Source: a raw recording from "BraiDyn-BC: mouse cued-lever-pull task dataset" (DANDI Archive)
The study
25 water-restricted, head-fixed mice were trained over 15 sessions to pull a lever with the right forelimb within 1 s of a tone and hold it for a water drop, while the dorsal cortex was imaged. The collection was made to link cortex-wide activity with movement and learning.

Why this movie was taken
It is one recording of many, not chosen for what it shows. Awake female VGluT1-Cre::Ai162 mouse, 194 days old, training day 2 (59 of 90 trials rewarded in the session). Wide-field imaging through intact skull; GCaMP6s in excitatory neurons reports population calcium, not single cells. Olfactory bulbs at top, visual cortex at bottom, left hemisphere on the left. Left panel: blue-excited fluorescence, fixed contrast. Right panel: blue minus violet dF/F (reduces blood-flow signals; some remain on vessels), against each pixel's 25th percentile in this clip, -5.5% (black) to +32.7% (white). An excerpt of 0-59.4 s, 199 frames, about 0.3 s apart, each averaging 9 raw frames, so faster changes are blurred. No scale. Tones (0.2 s) followed by successful pulls: 3.8, 29.1, 51.5 s; water: 4.0, 29.5, 51.7 s. Longer pulling bouts: 3.9-7.5, 29.5-34.2, 51.6-57.6 s; many shorter bouts occur between tones, and licking accompanies most.

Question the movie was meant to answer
Does cortical activity change around tones, pulls, licking and water, and if so where and when?

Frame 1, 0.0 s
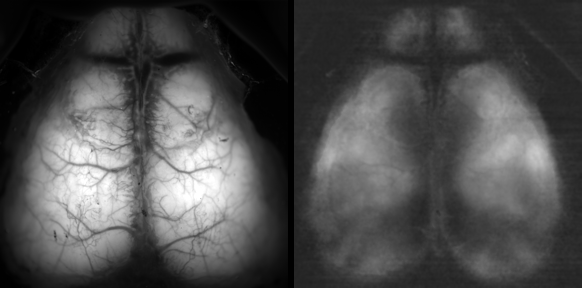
The dorsal cortex of an awake mouse is being read out through excitatory neurons carrying GCaMP6s, which brightens when spiking and synaptic input raise intracellular calcium. Each pixel pools many cell bodies, dendrites and axons, and the sensor's slow decay outlasts the spikes. Behind the olfactory bulbs lie the frontal motor areas, then somatosensory cortex laterally, retrosplenial cortex along the midline and visual cortex at the back. Blood in the midline sinus and branching surface veins absorbs light, which is why the vessels stand out in the raw fluorescence. Known wiring links these areas through the thalamus and callosum, so movement, touch and arousal can recruit both hemispheres. The experiment asks how this network changes as an early learner hears a tone, pulls with the right forelimb, and licks for water.

Nearly 4 s before the first listed tone, the cortex is already active. Calcium is about 20% above its low baseline in lateral, probably face-related somatosensory cortex and, almost as strongly, in probable forelimb cortex of both hemispheres. It is raised less in anterolateral frontal cortex, while medial frontal and retrosplenial cortex stay low. The bulbs and posterior visual cortex are modestly raised. The lever record has a short uncued pull at 0.1 s without lick contact, so limb movement is a likely companion; whisking is not recorded. One frame cannot show whether activity is rising or decaying.

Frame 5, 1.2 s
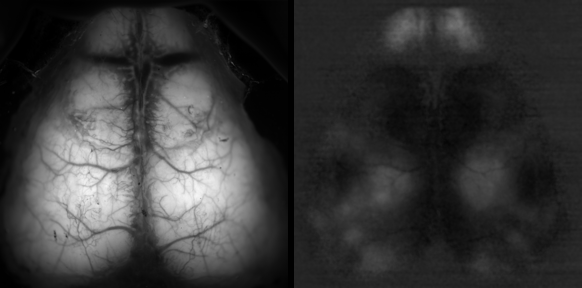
The cortex is coming down from a burst of activity that began before the clip, which settles the earlier question of whether calcium was rising or decaying. Frontal motor cortex falls first, reaching its low baseline by about 0.9 s and then slipping slightly below it. Lateral, probably face-related cortex follows, going from the most active area to one of the lowest. So fast a drop is close to GCaMP6s's own decay, suggesting that firing there had largely stopped near the start, as the short uncued pull recorded at 0.1 s ended.

Calcium outlasts this in a medial parietal patch in each hemisphere, probably trunk and hindlimb somatosensory cortex with adjoining association cortex, and in small posterior visual spots. These neurons either stopped later or are still receiving input, for instance touch and posture feedback from the pull. The olfactory bulbs follow a different time course: they jump to a peak at 0.3 s as cortex starts to fall, then decline slowly and are still bright at 1.2 s. Sniffing, which is not measured here, is a possible drive. No tone has sounded, so all this accompanies a self-initiated movement.

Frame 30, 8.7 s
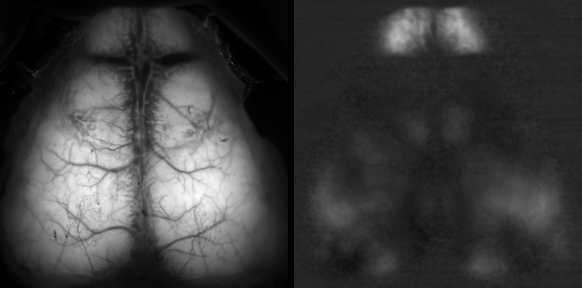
The first rewarded trial recruits much of the cortex, then activity moves backward as the bout ends. Before the tone, posterior cortex dips below baseline and frontal motor cortex rises slightly, possibly reflecting preparation. When the pull starts at 3.9 s, medial frontal and retrosplenial cortex rise first, reaching about 10% by 4.2 s, though nearby veins are also bright and may add to this. They are falling again by 4.8 s, while anterolateral frontal cortex peaks at 4.5 s and lateral sensorimotor cortex is high. Lick contacts run from 3.9 to 6.7 s, so mouth movements probably contribute. A focus in probable forelimb somatosensory cortex is almost twice as bright on the left at 4.8 s, opposite the pulling limb, and persists at 6.3 s, consistent with movement and touch feedback. Bright lines along the midline veins are probably residual blood-flow signal.

By 7.5 s, as pulling stops and after licking has ended, a peak appears in posterolateral, probably whisker-related cortex, stronger on the right, with visual and small medial frontal patches; forelimb cortex is still active. These are fading at 8.7 s. The bulbs, quiet at 2.4 s, reach about 22% at 7.8 s and outlast the cortical response, again suggesting a separate, perhaps sniff-related drive. With tone, pull and water nearly coincident, one trial cannot separate their effects.

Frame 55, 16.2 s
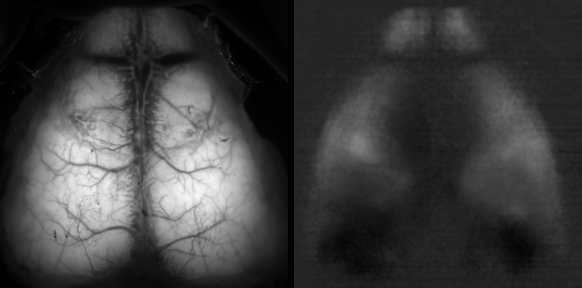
With no tone or water in this interval, the cortex goes through two more activity bursts, so cue and reward are not required to recruit these areas. Each matches a recorded uncued bout: lever pulling at 10.7-12.6 s with licks to 12.2 s, then pulling and licking together at 14.3-15.8 s. After a lull at 9.9 s, calcium rises broadly by 11.1 s, then concentrates by 12.3-12.6 s in probable forelimb somatosensory cortex and the medial parietal patches behind it. Both hemispheres take part, with the forelimb focus stronger on the left. By 13.8 s, about a second after the pull ends, most of the cortex has fallen below baseline, leaving faint retrosplenial and medial visual activity.

The second burst, seen at 15.0 s, again spares medial frontal cortex, while posterior visual cortex sinks below baseline by 16.2 s. The forelimb focus is again stronger on the left, as in the rewarded pull, consistent with right-limb use. Midline veins brighten sharply as each bout begins, at 11.1 and 14.4 s, so blood-flow signal may inflate the broad rise. The bulbs brighten late in each burst, toward 12.6 and 15.9 s, suggesting a lag rather than full independence from cortex.

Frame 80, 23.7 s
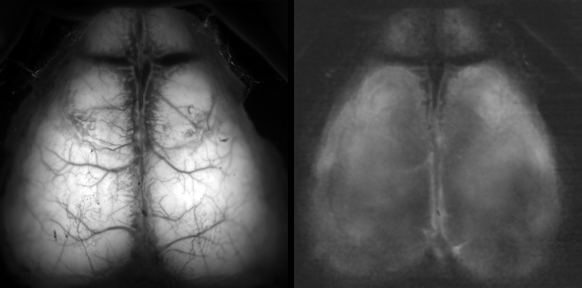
Without a tone or water, the cortex completes another burst and starts the next, repeating a sequence in which sensorimotor and midline areas largely alternate. At 17.4 s lateral cortex is near or below baseline and visual cortex well below, while retrosplenial and medial frontal neurons stay mildly raised; the body-movement sensor is almost at its lowest here, so this pattern accompanies stillness. By 18.6 s calcium rises in anterolateral frontal and lateral cortex more than in medial frontal cortex; at 19.5-19.8 s it peaks in probable forelimb and parietal cortex of both hemispheres. The driver is an uncued lever bout recorded at 18.1-20.0 s, with licks to 18.8 s, and its touch feedback.

Somatosensory cortex is below baseline by 21.3 s as visual cortex peaks, about twice as strongly on the left. Medial frontal and retrosplenial cortex rise most at 22.5 s around low medial parietal cortex, resembling the midline network described in resting mice, although lateral, whisker and visual areas rise too. Broad lateral activity returns by 23.7 s with a pull that begins at 23.2 s. The bulbs again lag, peaking at 20.1 s. Midline veins brighten most at 18.3 and 23.4 s, just after each pull begins, so early broad rises may include blood-flow signal.

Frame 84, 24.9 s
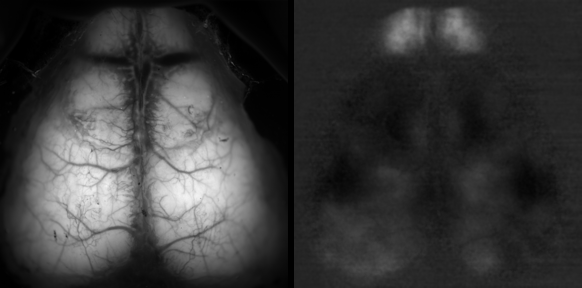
The cortex completes this uncued burst in about a second, as activity spreads backward and then collapses. By 24.0 s posterior cortex has joined the frontal and lateral areas; the midline veins have lost their bright signal while cortex stays high, so the broad rise is probably largely neuronal calcium. Frontal cortex then fades ahead of parietal and visual cortex. By 24.9 s, frontal patches beside the midline and probable whisker-related cortex in both hemispheres lie below baseline, with faint medial parietal and visual activity left, much as in the decay that opened the clip. Firing probably stopped almost everywhere as a movement ended, though residual blood-flow signal could deepen the fall.

A weak medial frontal strip remains visible at 24.6 s while retrosplenial cortex stays low, so these two midline areas need not rise together. The bulbs jump by 24.0 s, peak near 24.3 s and stay bright after cortex falls. This lag again suggests a separate drive, possibly sniffing.

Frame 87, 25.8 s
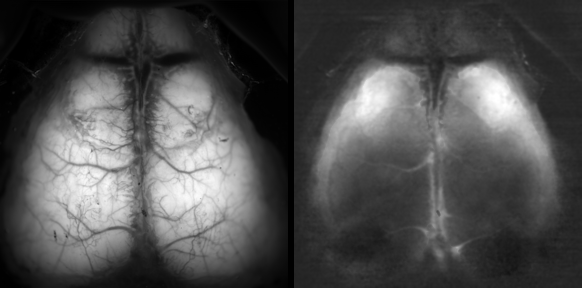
Less than a second after collapsing, the cortex starts another burst without a tone or water, and this time its start is visible. At 25.2 s calcium is at or below baseline almost everywhere. In the 25.5 s frame it rises together in anterolateral frontal cortex, to about 16%, and along the lateral edge of both hemispheres; by 25.8 s the frontal zone reaches about 31%. Medial frontal cortex rises less, parietal cortex only slightly, and visual cortex stays at or below baseline.

The behaviour sensors record one very short lever pull and one lick contact at 25.7 s, so the burst begins at, or just before, a brief combined movement. Anterolateral frontal cortex controls licking in other mouse studies and partly overlaps a forelimb area (PMC10255067), so its neurons could be commanding either act; the near-symmetry fits a mouth movement better than a right-forelimb pull alone. The midline veins light up only at 25.8 s, after the cortical rise has begun, so blood-flow signal may add a little to the later frame but does not explain the onset. The bulbs fade from the previous burst by 25.2 s and have not joined this one, consistent with their usual lag.

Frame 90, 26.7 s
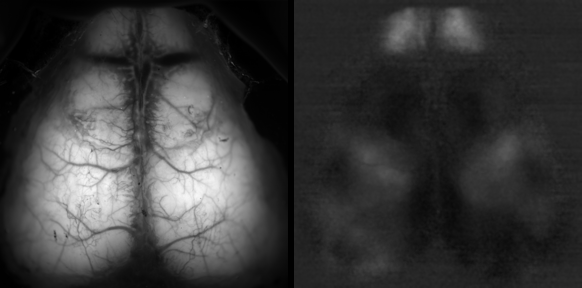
The uncued burst moves from frontal to limb-related cortex and then dies out, all within about a second. By 26.1 s anterolateral frontal cortex has lost half its signal. Probable forelimb cortex, already raised at 25.8 s, holds level to 26.4 s, while the medial parietal patches behind it climb to a peak at 26.4 s in both hemispheres. All are fading by 26.7 s, when medial frontal and retrosplenial cortex lie below baseline. Because the posterior peak comes after the pull and lick at 25.7 s, the order fits a motor command followed by touch and posture feedback, although spread through corticocortical connections could also produce it.

The frontal signal halves in about 0.3 s. That is within the range reported for GCaMP6s in transgenic mouse cortex (half-decay 0.36 ± 0.30 s in one line; PMC4177405), so firing there probably stopped almost at once. The vessel pattern barely shifts during the burst, so motion is unlikely to have made the peak, though residual blood-flow signal could deepen the later dip.

The olfactory bulbs start to brighten at 26.4 s and rise further as cortex collapses, repeating their lag. A sniff accompanying each bout is a plausible cause, but respiration is not shown.

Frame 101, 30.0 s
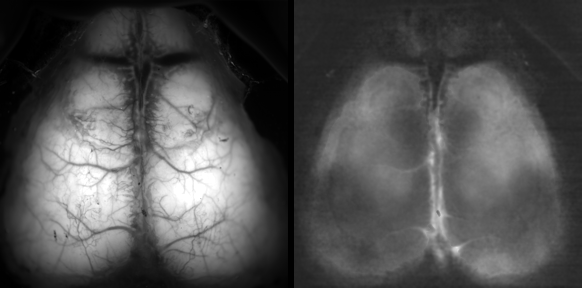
The second rewarded trial switches the cortex from a midline state to broad sensorimotor activity. After the last burst, calcium falls below baseline across most of the cortex by 27.3 s, then returns first in retrosplenial cortex. A weak lateral rise at 28.2 s gives way by 28.8 s to paired medial frontal and retrosplenial activity of about 7%, while medial parietal cortex stays low. This precedes the 29.1 s tone, so the cue did not cause it; body movement is close to its minimum, so it may reflect quiet waiting or preparation, but similar activity arose without a trial at 22.5 s.

At 29.4 s, no sharp tone response stands out, although averaging could hide a brief one. As pulling and licking start at 29.4-29.5 s, medial frontal and retrosplenial cortex climb further, to a peak at 29.7 s, then begin to fall as anterolateral frontal, lateral and probable limb cortex rise to 30.0 s in both hemispheres. This repeats the order of the first trial. The lack of left dominance suggests licking and general movement join the right-limb pull. Right visual cortex is brighter than left. The midline veins are brightest at 29.7 s, so blood-flow signal probably inflates the rise. The bulbs, below baseline since 27.6 s, have only begun to recover.

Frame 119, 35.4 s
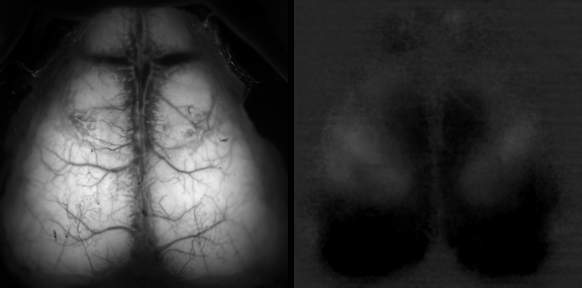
The second rewarded pull keeps limb-related cortex active for as long as the bout lasts, to 34.2 s. The broad rise that came with bright veins has faded by 30.9 s, but calcium stays high in probable forelimb somatosensory cortex and the medial parietal patches through 33.6 s. This outlasts GCaMP6s decay, so firing must be continuing, probably from holding or repeated pulling with touch and posture feedback; lick contacts also continue to 34.3 s. A second rise at 32.1-32.7 s, with milder vein signal, suggests renewed movement. Both hemispheres take part, with no steady left dominance, while medial frontal cortex stays low. Short uncued pulls gave short limb responses and this long pull a long one, so the limb signal appears to follow movement duration.

The forelimb foci are still bright at 34.5 s, just after the bout ends, when retrosplenial cortex is slightly raised. By 35.4 s only faint limb and parietal activity remains, and visual cortex has sunk to the bottom of the display range. Reduced visual firing could explain that dip, though delayed blood-flow signal may deepen it. The bulbs peak near 30.9 s, about a second after the frontal peak, then fall to a low plateau by 32.1 s although pulling continues, so they seem tied to the start of the bout more than to its duration.

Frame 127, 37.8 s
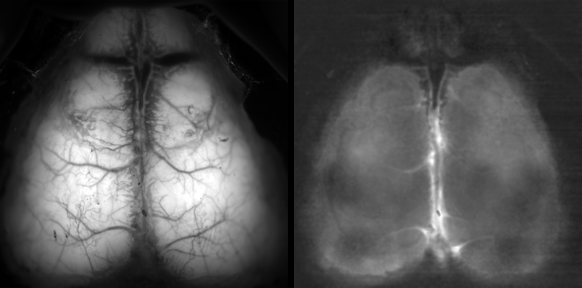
With the second bout over and no pull or lick recorded between 34.3 and 37.5 s, the cortex swings back to its midline and visual state, then begins another broad rise. Limb and parietal calcium falls to or below baseline by 35.7 s. By 36.3 s retrosplenial, medial frontal and visual cortex are raised while medial parietal and neighbouring limb cortex lies low, most deeply on the right. This alternation, as at 28.8 s, comes when the body-movement sensor is near its minimum, so it fits quiet between movements. Visual cortex climbs out of its deep trough within a second, a rebound quick enough to suggest renewed firing. By 36.9 s its centre, probably primary visual cortex, has dimmed inside a brighter rim, perhaps higher visual areas staying active longer.

At 37.5 s, as an uncued pull and licking begin, both hemispheres rise, and the midline veins are already bright. By 37.8 s the veins outshine cortex, so blood-flow signal probably contributes some of this rise; the vessel pattern itself does not move sideways. The probable forelimb focus, clearer on the left, is more convincingly neuronal. The bulbs, below baseline from 35.7 s, only begin recovering at 37.8 s, again lagging.

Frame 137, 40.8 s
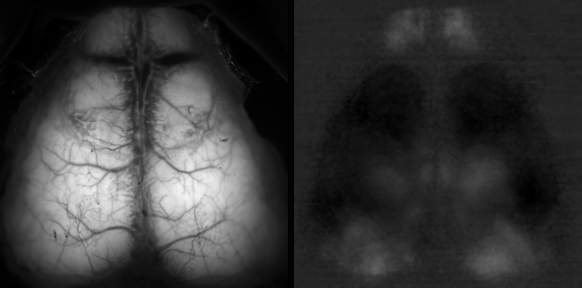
The renewed burst is mostly neuronal: limb and lateral calcium climbs through 38.4-38.7 s while the midline vein signal dims, so blood flow or motion cannot explain the peak. Anterolateral frontal, lateral and probable forelimb cortex rise together, with medial frontal and retrosplenial cortex raised less and falling, as in the rewarded pulls, though no tone or water occurs here. The movement is an uncued lever bout that lasts to 39.5 s, with licks to 38.6 s. Frontal cortex drops sharply by 39.3 s, soon after licking stops, while limb and parietal neurons stay active until about 40.2 s, as expected if they follow the continuing pull and its touch and posture feedback.

The forelimb focus, clearer on the left at first, becomes stronger on the right by 39.0-39.3 s. That argues against right-limb input alone and may reflect the left limb or a posture shift.

By 40.8 s frontal and lateral cortex lie below baseline, leaving weak right parietal and stronger visual activity. The bulbs again lag: they climb as frontal cortex falls, peak at about 20% at 39.9 s, and have largely faded by 40.8 s.

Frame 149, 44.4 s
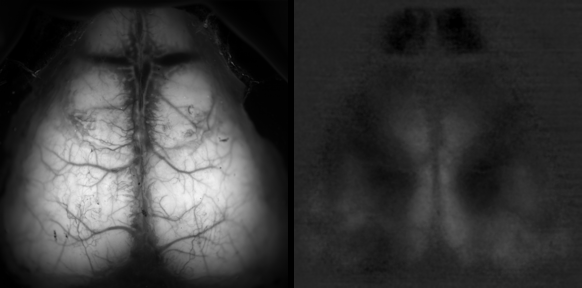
The cortex runs another burst with no tone or water, then passes through a widespread trough before returning to its midline state. At 41.4 s medial and anterolateral frontal neurons rise together, with weak retrosplenial activity, and all three peak at 41.7 s, when a short lever pull (41.6-42.2 s) and a lick contact begin. By 42.0 s frontal calcium is already halving as probable forelimb and parietal cortex reach their peak, again the frontal-first order. The vein signal is modest, so blood flow is a less likely explanation for the broad rise, and the recorded uncued movement is the probable drive.

By 42.6 s frontal and retrosplenial cortex have dropped below baseline while weak limb and parietal activity remains. Visual cortex is brighter on the left, and at 43.2 s the right side is far below baseline, so the two sides can briefly diverge.

Most of the cortex is low through 43.8 s. Retrosplenial cortex then jumps to about 8% at 44.1 s with a smaller medial frontal rise, around low medial parietal cortex, and both are already fading at 44.4 s. Sensorimotor and midline areas therefore do not simply trade places. The bulbs peak at 42.3 s, again late, then sink well below baseline.

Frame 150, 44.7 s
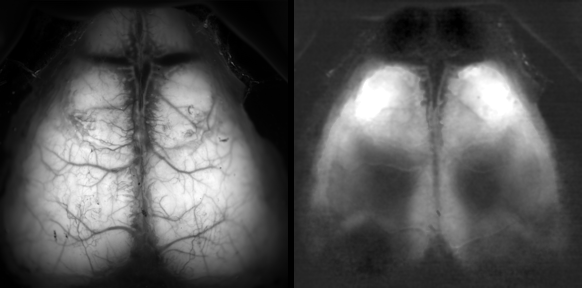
With no tone or water, anterolateral frontal cortex fires up abruptly in both hemispheres, going from near baseline to the top of the display range (about 33%) within one 0.3 s step. Calcium also rises along the lateral edge, in probable face-related cortex, so the pattern resembles the 25.5-25.8 s onset. A lever pull is recorded from 44.7 s and a lick contact at 44.9 s, so the burst starts with a combined limb and mouth movement. The vessel pattern barely shifts; the faint edges outside the brain brighten in step with frontal cortex at many times, as light scattered from bright tissue would, and do not imply motion.

Events this large, brief, frontal and symmetric have also been described as interictal-like discharges in some GCaMP6 mouse lines (PMC5604087). The tie to a recorded movement favours motor activity here, but field potentials would be needed to decide.

Medial frontal and retrosplenial cortex, already raised at 44.4 s, brighten further instead of dropping out, so the midline state and a sensorimotor burst can overlap. Medial parietal cortex rises only slightly, and left visual cortex stays low, as expected if touch and posture feedback has not yet arrived. The bulbs remain below baseline, consistent with their usual lag.

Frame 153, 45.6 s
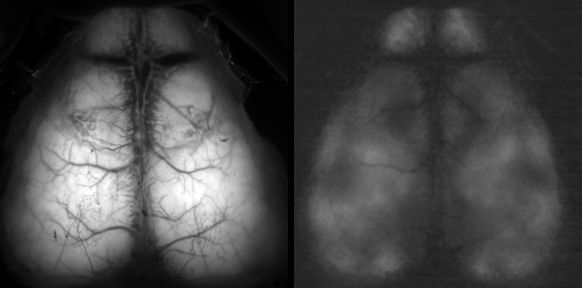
With no tone or water, the uncued burst passes through frontal cortex and leaves a moderate posterior response within about a second. Anterolateral frontal calcium has dropped by 45.0 s, halves again by 45.3 s and is down to about 5% by 45.6 s. Medial frontal and retrosplenial cortex fall too, so their overlap with the burst was brief. Meanwhile medial parietal cortex climbs out of its trough to about 9%; by 45.6 s activity of similar size remains there, in probable forelimb and posterolateral, probably whisker-related cortex, with less in visual cortex. The lever pull lasts to 45.4 s with one lick contact at 44.9 s, so this again fits a motor command followed by sensory feedback, though corticocortical spread is possible.

The frontal signal halves in about 0.3 s, near the fast end of what transgenic GCaMP6s allows, so frontal firing probably ended almost as soon as the pull was under way. The midline veins, already raised at 44.7 s, peak at 45.0 s, after frontal cortex, so blood-flow signal does not explain the frontal peak. The bulbs stay near baseline to 45.3 s, then brighten sharply at 45.6 s, almost a second after frontal cortex, keeping their usual lag.

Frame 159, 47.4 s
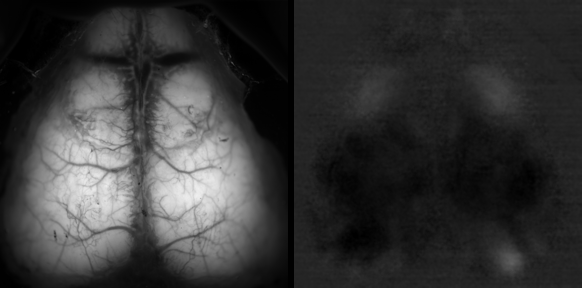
The uncued burst dies out everywhere, and anterolateral frontal cortex then restarts nearly alone, with no tone due until 51.5 s. Frontal and retrosplenial calcium falls to or below baseline by 45.9 s. Limb and medial parietal patches fade more slowly, reaching baseline at about 46.2 s, and stand out faintly from a darker surround at 46.5 s, as expected if sensory feedback ends last or the sensor is simply decaying there. By 46.8 s nearly all cortex is below baseline, so firing is probably low, though delayed blood-flow signal may deepen the trough. The bulbs stay bright through 46.2 s and then drop, again outlasting frontal cortex.

Anterolateral frontal cortex goes from far below baseline at 47.1 s to modestly above it at 47.4 s in both hemispheres, slightly stronger on the right. Somatosensory cortex stays low and the midline veins are dark, so this looks like a genuine neuronal onset. No pull or lick has been recorded since 45.4 s and body movement is at its lowest in the clip, so these neurons start before any detected movement and may be preparing one. A small right visual focus regrows from 47.1 s while left visual cortex stays low, suggesting local, one-sided drive.

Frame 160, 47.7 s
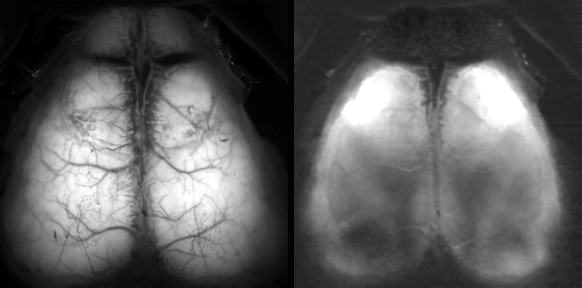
Anterolateral frontal cortex turns its modest rise at 47.4 s into a full bilateral burst, reaching the top of the display range one 0.3 s step later, still about 4 s before the next tone. Because these same patches rose first, while somatosensory cortex was low and the veins dark, the burst probably starts with neuronal firing there. No lick contact is recorded, and the next lever event, a single short pull, is logged at 48.2 s, up to half a second later. A command for that pull, with a mouth movement that missed the lick sensor, is a plausible reading; a large, brief, symmetric frontal discharge unrelated to the pull cannot be excluded.

Calcium now lifts across both hemispheres, more along the lateral, probably face-related edge and in medial frontal cortex than in medial parietal and left visual cortex. This repeats the 44.7 s pattern, before any sensory feedback peak. Posterior cortex, low a moment earlier, also rises; scattered light from so bright a frontal zone may add to this, whereas the vessel pattern barely shifts, so motion is unlikely to have produced the spread. The right visual focus is now largely absorbed into a broader posterior rise. The bulbs remain near baseline, so they have not joined the burst.

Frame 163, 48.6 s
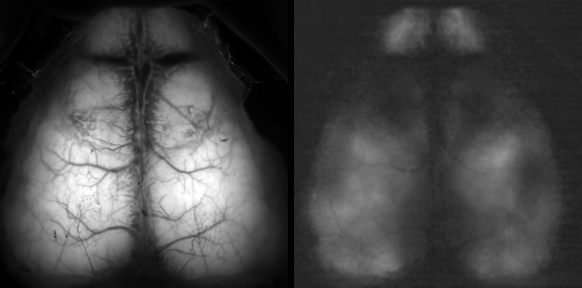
With no tone or water, the burst again moves from frontal cortex to limb and posterior cortex, repeating the 25.8 and 44.7 s sequence. A single short pull is logged at 48.2 s, without licking. Anterolateral frontal calcium has lost about a third of its displayed peak by 48.0 s, about three-quarters by 48.3 s, and is near baseline at 48.6 s, so frontal neurons were already falling silent when the lever moved. That rate is fast but within what transgenic GCaMP6s allows.

Probable forelimb somatosensory cortex, raised on both sides with the burst, stands out as a focus once frontal activity clears at 48.3 s. It is somewhat stronger on the right through 48.6 s, as at 39.3 s, so right-limb input alone does not explain it; the left limb or a posture shift may contribute. Medial parietal, posterolateral and visual neurons remain raised at 48.6 s while medial frontal and retrosplenial cortex fall, consistent with sensory feedback from the pull or corticocortical spread. Left visual cortex, low until 48.0 s, now joins in. The bulbs brighten by 48.3 s and stay raised at 48.6 s, keeping their lag.

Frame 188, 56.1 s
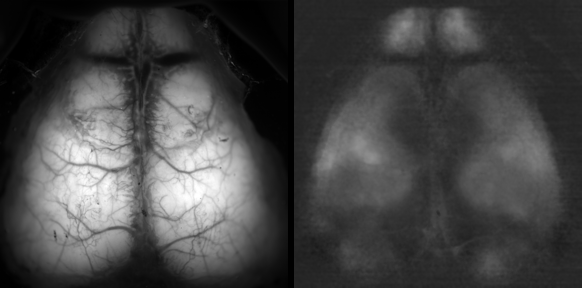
The third rewarded trial lifts the cortex out of a deep, quiet trough into a sustained sensorimotor state. By 49.8 s calcium is at or below baseline almost everywhere. Faint paired medial frontal patches stand out then and at 51.0 s, before the 51.5 s tone, but only at about baseline level against a darker surround, so any waiting or preparation signal is weak.

At 51.6 s, as pulling begins, medial frontal and retrosplenial cortex rise first; they are falling by 52.2 s as anterolateral frontal, lateral and posterior visual cortex peak. Bright midline veins mean blood-flow signal probably inflates this rise, especially near the midline, and tone, pull, lick and water cannot be separated.

As the bout continues, probable forelimb and medial parietal neurons stay active through 56.1 s, too long for sensor decay alone. They surge again at 54.0-54.6 s with a second vein flash, probably a renewed pull. The forelimb focus is stronger on the left from 52.5 s, fitting touch and posture feedback from the right limb more clearly than in the second trial. Visual activity fades through the bout, while lateral, probably face-related cortex stays raised as licking continues. The bulbs, far below baseline at 51.0 s, again join late, peaking near 53.4 s, but stay bright alongside cortex.

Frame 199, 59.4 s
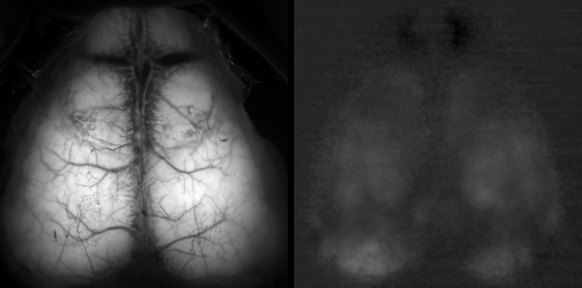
The cortex ends the third rewarded bout with one more surge that moves backward and then fades. At 56.7 s limb-related and lateral neurons brighten in both hemispheres, and the left forelimb bias gives way to near balance, at most slightly right-favouring, so right-limb feedback alone no longer fits. Anterolateral frontal calcium falls by 57.3 s while limb and parietal activity holds. At 57.6 s, as pulling stops and about a second after the last lick, the peak reaches posterolateral, probably whisker-related cortex, stronger on the right, as at the end of the first bout. The veins are dark, favouring a neuronal origin.

By 58.2 s retrosplenial patches stand out beside weak, fading medial frontal ones as frontal cortex drops to baseline; by 58.8 s most areas are quiet. Weak parietal and left-biased visual activity remains at 59.4 s. The bulbs peak at 57.6 s, then fall below baseline by the end.

Across the clip, activity rises around rewarded pulls, but nearly every uncued pull bout on the lever record has a similar burst, which points to movement more than tone; three trials cannot separate pull, lick and water.

